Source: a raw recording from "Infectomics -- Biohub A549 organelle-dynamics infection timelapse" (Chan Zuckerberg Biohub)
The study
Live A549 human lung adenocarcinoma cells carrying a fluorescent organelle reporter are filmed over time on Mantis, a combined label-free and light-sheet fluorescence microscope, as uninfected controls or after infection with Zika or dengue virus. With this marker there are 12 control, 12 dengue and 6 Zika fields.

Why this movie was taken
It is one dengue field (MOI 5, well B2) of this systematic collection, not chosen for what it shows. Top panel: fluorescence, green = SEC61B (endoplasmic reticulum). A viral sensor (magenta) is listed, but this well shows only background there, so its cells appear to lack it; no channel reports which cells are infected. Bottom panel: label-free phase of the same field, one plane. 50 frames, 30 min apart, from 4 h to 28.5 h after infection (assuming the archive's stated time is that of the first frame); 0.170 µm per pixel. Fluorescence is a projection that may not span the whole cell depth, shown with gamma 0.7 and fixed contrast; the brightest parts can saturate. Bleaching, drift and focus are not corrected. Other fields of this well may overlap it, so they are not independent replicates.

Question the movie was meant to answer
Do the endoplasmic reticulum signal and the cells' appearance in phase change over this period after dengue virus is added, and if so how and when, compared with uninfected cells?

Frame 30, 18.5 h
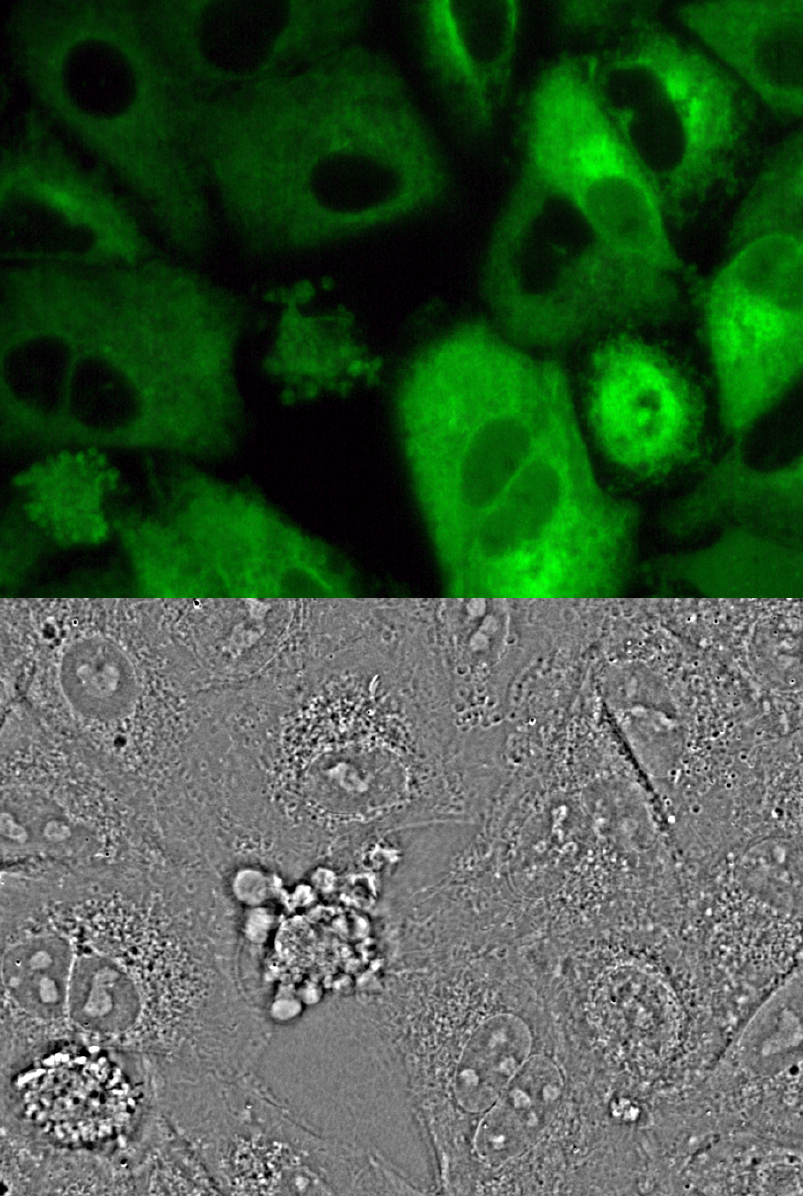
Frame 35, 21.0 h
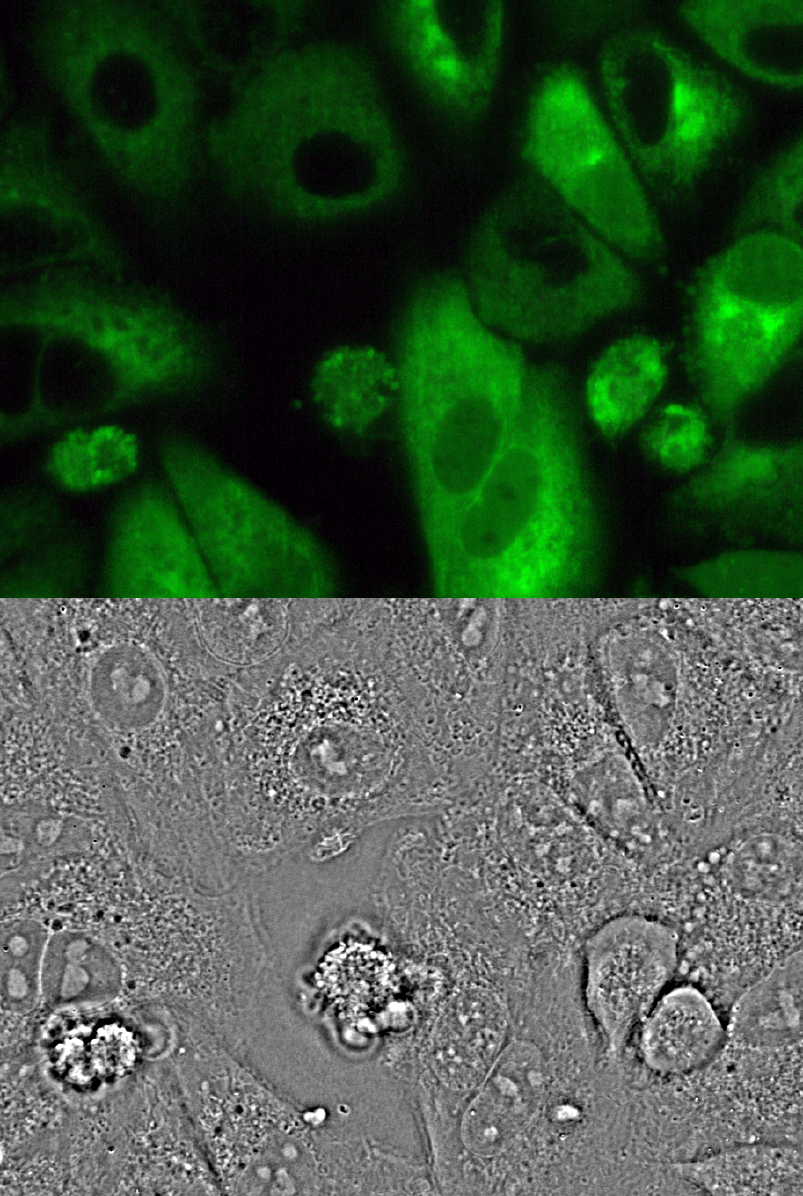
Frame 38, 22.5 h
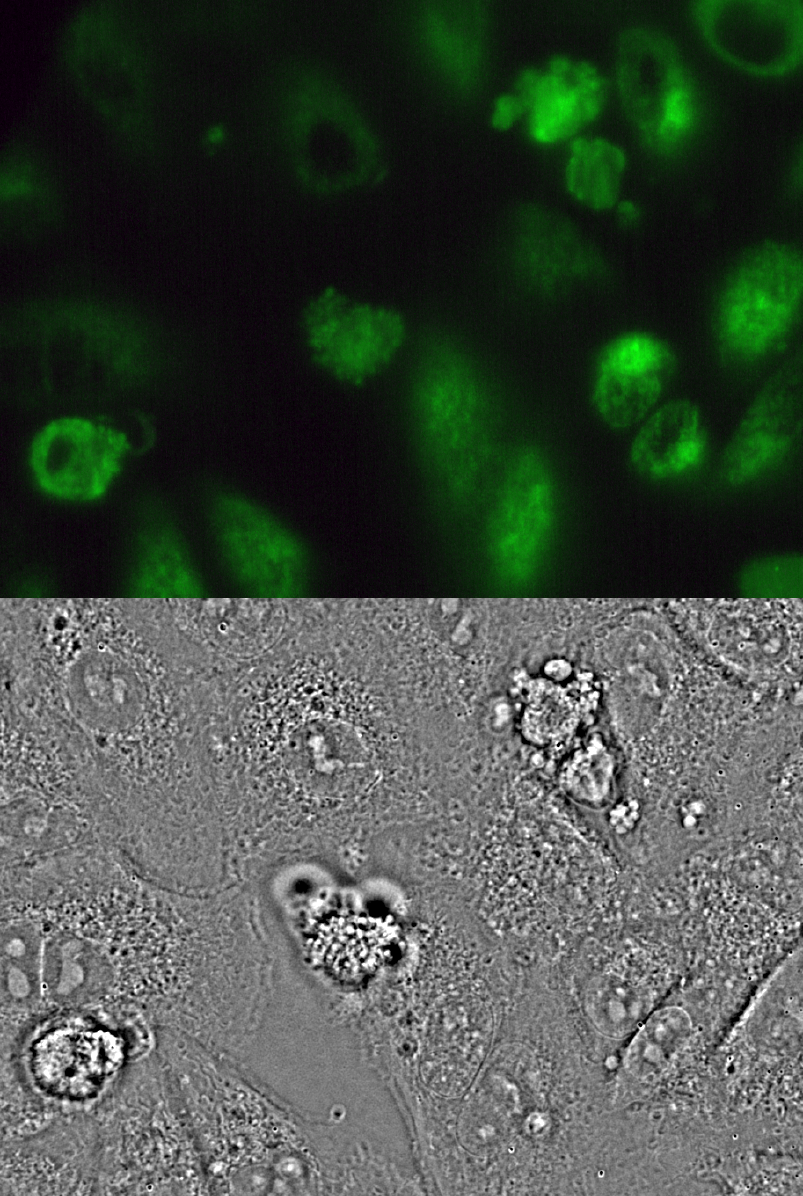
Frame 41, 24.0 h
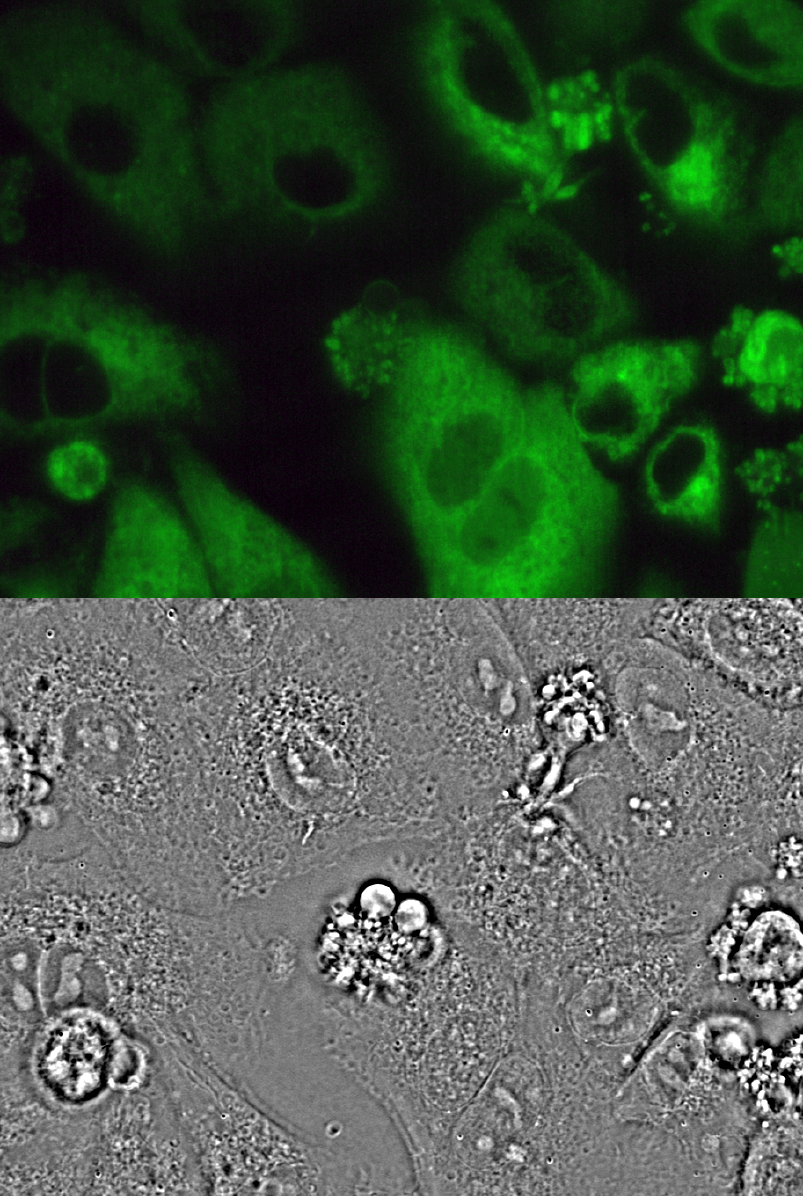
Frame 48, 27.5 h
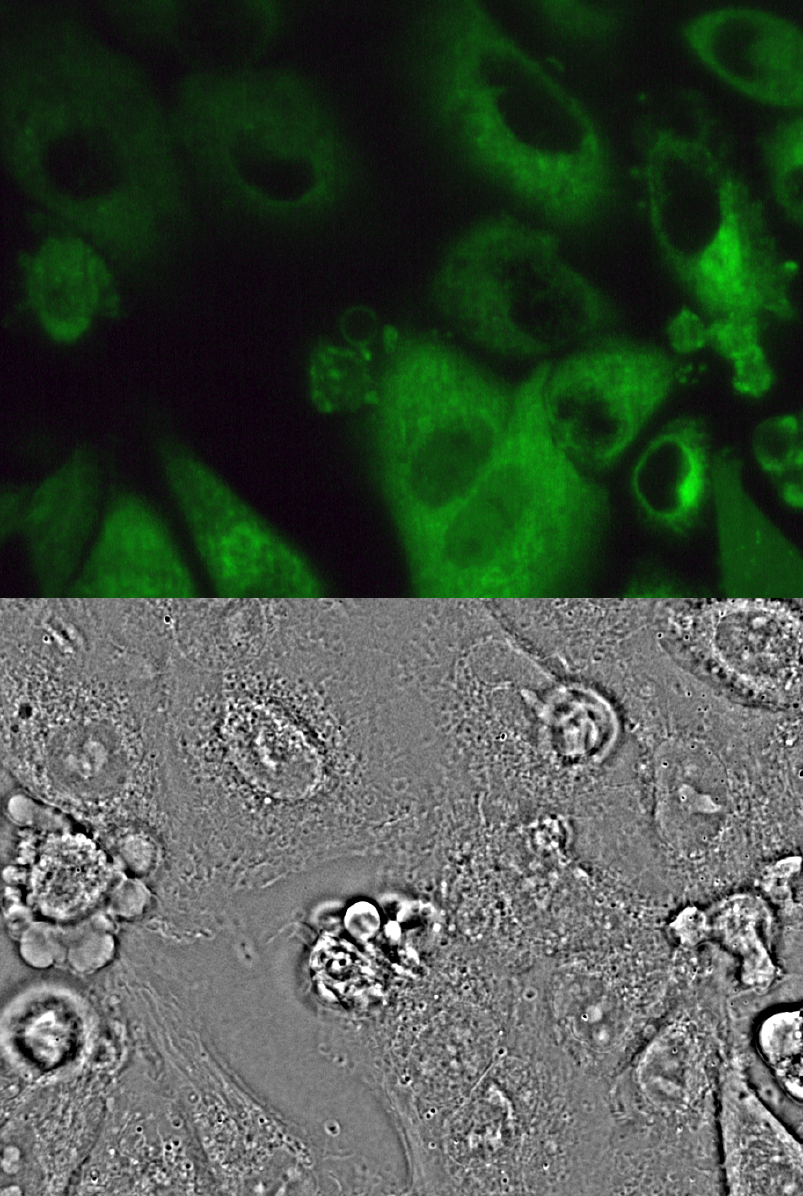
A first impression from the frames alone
One surviving cell gathers its ER into a compact patch beside the nucleus and keeps it for about 10 h. Seen: SEC61B starts to concentrate on one side of the cleft nucleus at about 18 h and is compact by 21 h, when its peak is nearly twice that of the cell's densest ER at 13.5 h (earlier note) while the field dims. The patch stays through depth shifts to 28.5 h, and the cell remains spread. At 25 h it seems to surround a small round ER-poor spot. Known: orthoflaviviruses can concentrate ER into perinuclear replication compartments. Inference: this is the best single-cell candidate for viral ER remodelling here, and the poor spot could be a centrosome/Golgi zone, vacuole or viral compartment. One-sided ER also occurs in uninfected cells.

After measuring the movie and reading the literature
Dengue-exposed cells pack ER into patch beside nucleus
In all three dengue movies examined, some cells gather their endoplasmic reticulum into a bright compact patch against the nucleus from about 13 to 18 hours after virus is added, much as published for dengue and related viruses; the cell singled out here is an ordinary example, and whether it is infected was not tested.

Infection of this cell was not tested: well B2 has no sensor, nothing was stained, and all three controls share one well. One of those controls also shows a rise in compact ER peaks. The viral reading below is therefore an inference.

The observation itself stands. The cell's ER, already heavier on one side of a cleft nucleus by 10 h, tightens against the nucleus and brightens. Its linearised SEC61B peak goes from 0.54 at 13.5 h to 0.95 at 21 h while the field's typical cytoplasm dims, and the area above 60% of the peak falls from 76-92 to 18-35 square micrometres. It loosens to 30-69 after 24 h but persists to 28.5 h, and the cell remains spread. Compaction begins around 15-16 h and is steady from 18 h. An ER-poor centre is clear in 3 of 5 frames measured. The projection may miss part of the cell, so depth shifts could exaggerate the brightening or the hole; they do not readily explain a peak that rises while the field falls.

It is not a special cell. Similar patches are visible in 3 of 3 dengue movies from two wells. Compact peaks per frame rise 3.2, 4.9 and 4.3-fold in the dengue movies between the first six hours and 15-20.5 h; the controls change 0.8, 0.7 and 2.9-fold. The fold change of one control thus approaches that of the main movie. In absolute terms all three dengue movies exceed all three controls from then on. The counter includes some false peaks and is inflated at depth shifts. In C4 a viral sensor enters nuclei from about 8 h, before patches multiply, and 69 of 81 compact peaks lie near sensor-positive nuclei; almost every C4 cell is positive, so this is supportive only.

I favour dengue-induced ER clustering at about 70%, with ordinary polarised ER the main rival. The phenomenon is established. The nearest paper opened, PMC10754076, shows live concentration of ER into perinuclear compartments from about 16 h in Zika infection and reports the same for dengue; PMC8699624 describes compact toroidal viroplasms beside dented nuclei for both viruses; PMC9640912 reports perinuclear ER gain with reporter entry from about 8 h in dengue. Patch formation is therefore not new.

One loose end is weak but worth a test: in one sibling field, two apparent sister cells lost their patches after about 20-24 h, and one division gave a daughter with a patch and one without. Dimming or depth could contribute. Following sensor-positive C4 cells, with NS4B or dsRNA staining before and after loss, would decide it.

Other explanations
Ordinary polarised or crowded ER of an uninfected cell (about 18%): controls show one-sided dense ER, e.g. the bright pair in B1_001000 frames 36-50 and the lower-right cell of B1_000000, one control's compact-peak count rises 2.9x, and the target's own ER was one-sided early. Against: control masses look broader and late counts are lower. Generic ER stress or pre-death compaction (about 8%): neighbours die from 18 h, but the target stays spread for 10 h; not tested with a stress marker, and could coexist with infection. Focus, projection or display artefact as main cause (about 4%): the projection may not span the cell and depth shifts change areas (17.5 h), so a change in sampled depth could add to apparent brightening and could create or hide the ER-poor spot; but the field median falls while the peak rises, saturation is negligible, and the patch persists through depth shifts. The ER-poor spot as centrosome/Golgi region, vacuole or viral core: not separable here.

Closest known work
Nearest: PMC10754076 (opened in passages): live super-resolution imaging of an ER marker; ER clusters form, merge and converge on a perinuclear 'main replication compartment', rising from 16 h, in >80% of Zika-infected cells at 32 h; dengue said to do the same in its Figure S2B-E (not seen). Same: perinuclear ER concentration and approximate timing. Differs: HeLa in the captions read, mainly Zika, infection verified there and not here. It speaks of an 'irreversible trend of ER centralization', inferred from clusters rarely dividing. PMC8699624 (opened in passages): ER condenses into a toroidal or spherical viroplasm beside a bean-shaped nucleus, centrosome associated; DENV-2 likewise, mature at 48 h. Same: shape, hole, nuclear dent. Differs: SNB19 cells, mainly Zika, fixed staining, slower dengue. PMC9640912 (opened in passages): live DENV-infected U2OS cells; reporter becomes nuclear from about 8 h and perinuclear ER signal increases with it, unlike mock. Same: sensor timing and ER rise. Differs: intensity, a compact patch not reported in the passages read. PMC7708840 and PMC11915877 (abstracts only): central ER matrices with Zika; JEV NS1 concentrates ER perinuclearly. Left as new: nothing about patch formation; only the unproven patch loss in the novel case.

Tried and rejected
The first compact-peak filter used too strict a phase-texture cut-off (22, below the 5th percentile) and missed the target and obvious patches, so its near-zero counts were discarded and the cut-off was relaxed; the cut-offs were thus tuned with the movies in view, not blind. A first attempt at tracking the target printed only positions and field means. Uniqueness ('one surviving cell', 'best single-cell candidate') was rejected: sibling and C4 fields have many clear cases. 'No rise in controls' was rejected: 1 of 3 controls rose. Novelty of the patch and of its ER-poor centre was rejected after reading PMC10754076 and PMC8699624.

